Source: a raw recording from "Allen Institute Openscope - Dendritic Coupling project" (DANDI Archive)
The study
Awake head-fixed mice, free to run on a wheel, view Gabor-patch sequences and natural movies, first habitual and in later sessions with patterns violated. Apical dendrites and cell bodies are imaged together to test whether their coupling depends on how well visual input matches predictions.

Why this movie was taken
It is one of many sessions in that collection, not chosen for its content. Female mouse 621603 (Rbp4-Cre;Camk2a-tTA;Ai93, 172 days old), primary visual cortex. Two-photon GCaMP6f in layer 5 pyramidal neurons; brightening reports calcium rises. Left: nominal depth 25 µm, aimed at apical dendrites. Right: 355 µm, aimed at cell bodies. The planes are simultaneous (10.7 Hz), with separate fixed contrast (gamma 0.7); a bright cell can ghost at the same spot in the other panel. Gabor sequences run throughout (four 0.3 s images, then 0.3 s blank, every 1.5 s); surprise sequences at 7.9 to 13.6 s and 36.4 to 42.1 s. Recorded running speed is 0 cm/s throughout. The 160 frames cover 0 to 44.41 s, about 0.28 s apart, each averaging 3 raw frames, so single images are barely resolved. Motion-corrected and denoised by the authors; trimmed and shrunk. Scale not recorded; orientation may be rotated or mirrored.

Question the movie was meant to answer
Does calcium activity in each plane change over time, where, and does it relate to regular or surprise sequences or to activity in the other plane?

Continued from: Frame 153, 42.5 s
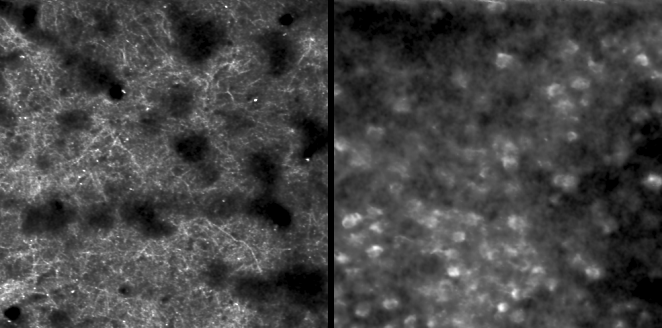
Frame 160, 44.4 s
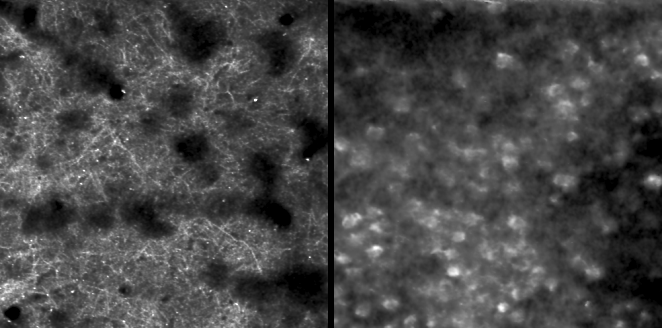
A single layer 5 neuron fires a brief burst as regular sequences resume, and the field ends with only sparse, weak activity. A lower soma right of centre, already slightly raised at 42.5 s, flares at 42.7 s, around the switch from first to second Gabor. It is much dimmer by 43.0 s and near baseline by 43.6 s, so probably only a few spikes were involved. Its neighbours do not join in.

A tiny upper-central spot, probably a dendrite crossing the plane, and a small upper-left cell peak at 43.9 s, then fade. The cell is already rising at 43.6 s, around the blank, so the next opening Gabor probably did not trigger it; the spot rises mainly at 43.9 s.

The tuft shows no branch event, so these deep events have no visible partner. Across the movie, large flares are sparse and shifting, but the deep plane also carries a faint rhythm in step with the sequences: its overall signal rises about 5% around the second Gabor in 24 of 29 sequences and falls by the blank, in both sequence types. A left-hand group favours the second Gabor and a lower-right soma the third to fourth. Eight surprise sequences reveal no consistent violation response, although two large tuft events coincide with violations, and tuft-soma coupling remains unproven.

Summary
Layer 5 pyramidal neurons combine input near the soma with input to the apical tuft, and spikes or dendritic calcium events can link the two. In this stationary mouse, strong activity was sparse in both planes and the active set kept changing. Individual somata flared and mostly recovered within about a second (3.6 to 5.6 s, 18.7 to 19.8 s, 41.3 to 42.5 s), fitting short spike bursts followed by calcium clearance. Beneath these flares, the deep plane kept a faint rhythm: its overall signal rose about 5% around the second Gabor and fell by the blank in 24 of 29 sequences. A left-hand group of somata repeatedly rose at that phase (3.6 to 4.2, 8.4, 19.0, 26.5, 37.1 s), and one lower-right soma peaked near the fourth image in at least ten sequences from 10.3 to 39.1 s, skipping the rest. Tuft branches lit in brief multi-segment events (1.7, 6.4, 13.7, 15.4, 26.3, 28.8, 36.0, 37.7 s). By 44.4 s both planes resembled their early state.

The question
Calcium activity clearly changes in both planes and is partly locked to the sequences. The 1.5 s rhythm also appears in the deep plane of this mouse's other Gabor session and is absent during natural movies, so it is visual rather than intrinsic. The superficial mesh rises about 2.5% in step, part of which may be scattered light. No consistent surprise response appears across eight surprise sequences: the change after the fourth image is similar in surprise and regular sequences, and several flares began before the violation (10.1, 36.9, 38.5, 41.1 s). Two large tuft events did begin during a violation (13.4 and 37.4 s), but the other six violations evoked none so large, and comparable events occurred in regular sequences. Coupling is unresolved. Tuft and soma coincide at 4.7, 15.9, 26.3 to 26.5 and 28.8 s, and one branch-soma pairing recurs (31.3 to 31.6 and 40.2 to 40.5 s), but many somatic bursts have no visible partner and no branch can be traced.

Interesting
1. Distant tuft segments light together, yet the upper-right and lower-left branches that fired together at 13.7 s fired separately at 35.2 and 36.0 s, so some events probably recruit several arbors. In other V1 layer 5 neurons, tuft events are nearly always shared across the tuft and seen in the soma, while about 40% of somatic events do not reach it (PMC6974354); unseen somata are thus likelier than isolated branch spikes. Sparse labelling with reconstruction would test this.

2. The lower-right soma peaks late in both regular and surprise sequences. This may reflect tuning to the third or fourth Gabor, or learned sequence position. Confidence in the phase is high, in the cause low. Shuffling image order would separate them.

3. In the published task, sensitivity to violations grew over days in distal apical dendrites and shrank in somata (PMC10860604). The tuft events at 13.7 and 37.7 s would fit that, but two cases are too few. Averaging all surprise sequences of the session, plane by plane, would test it.

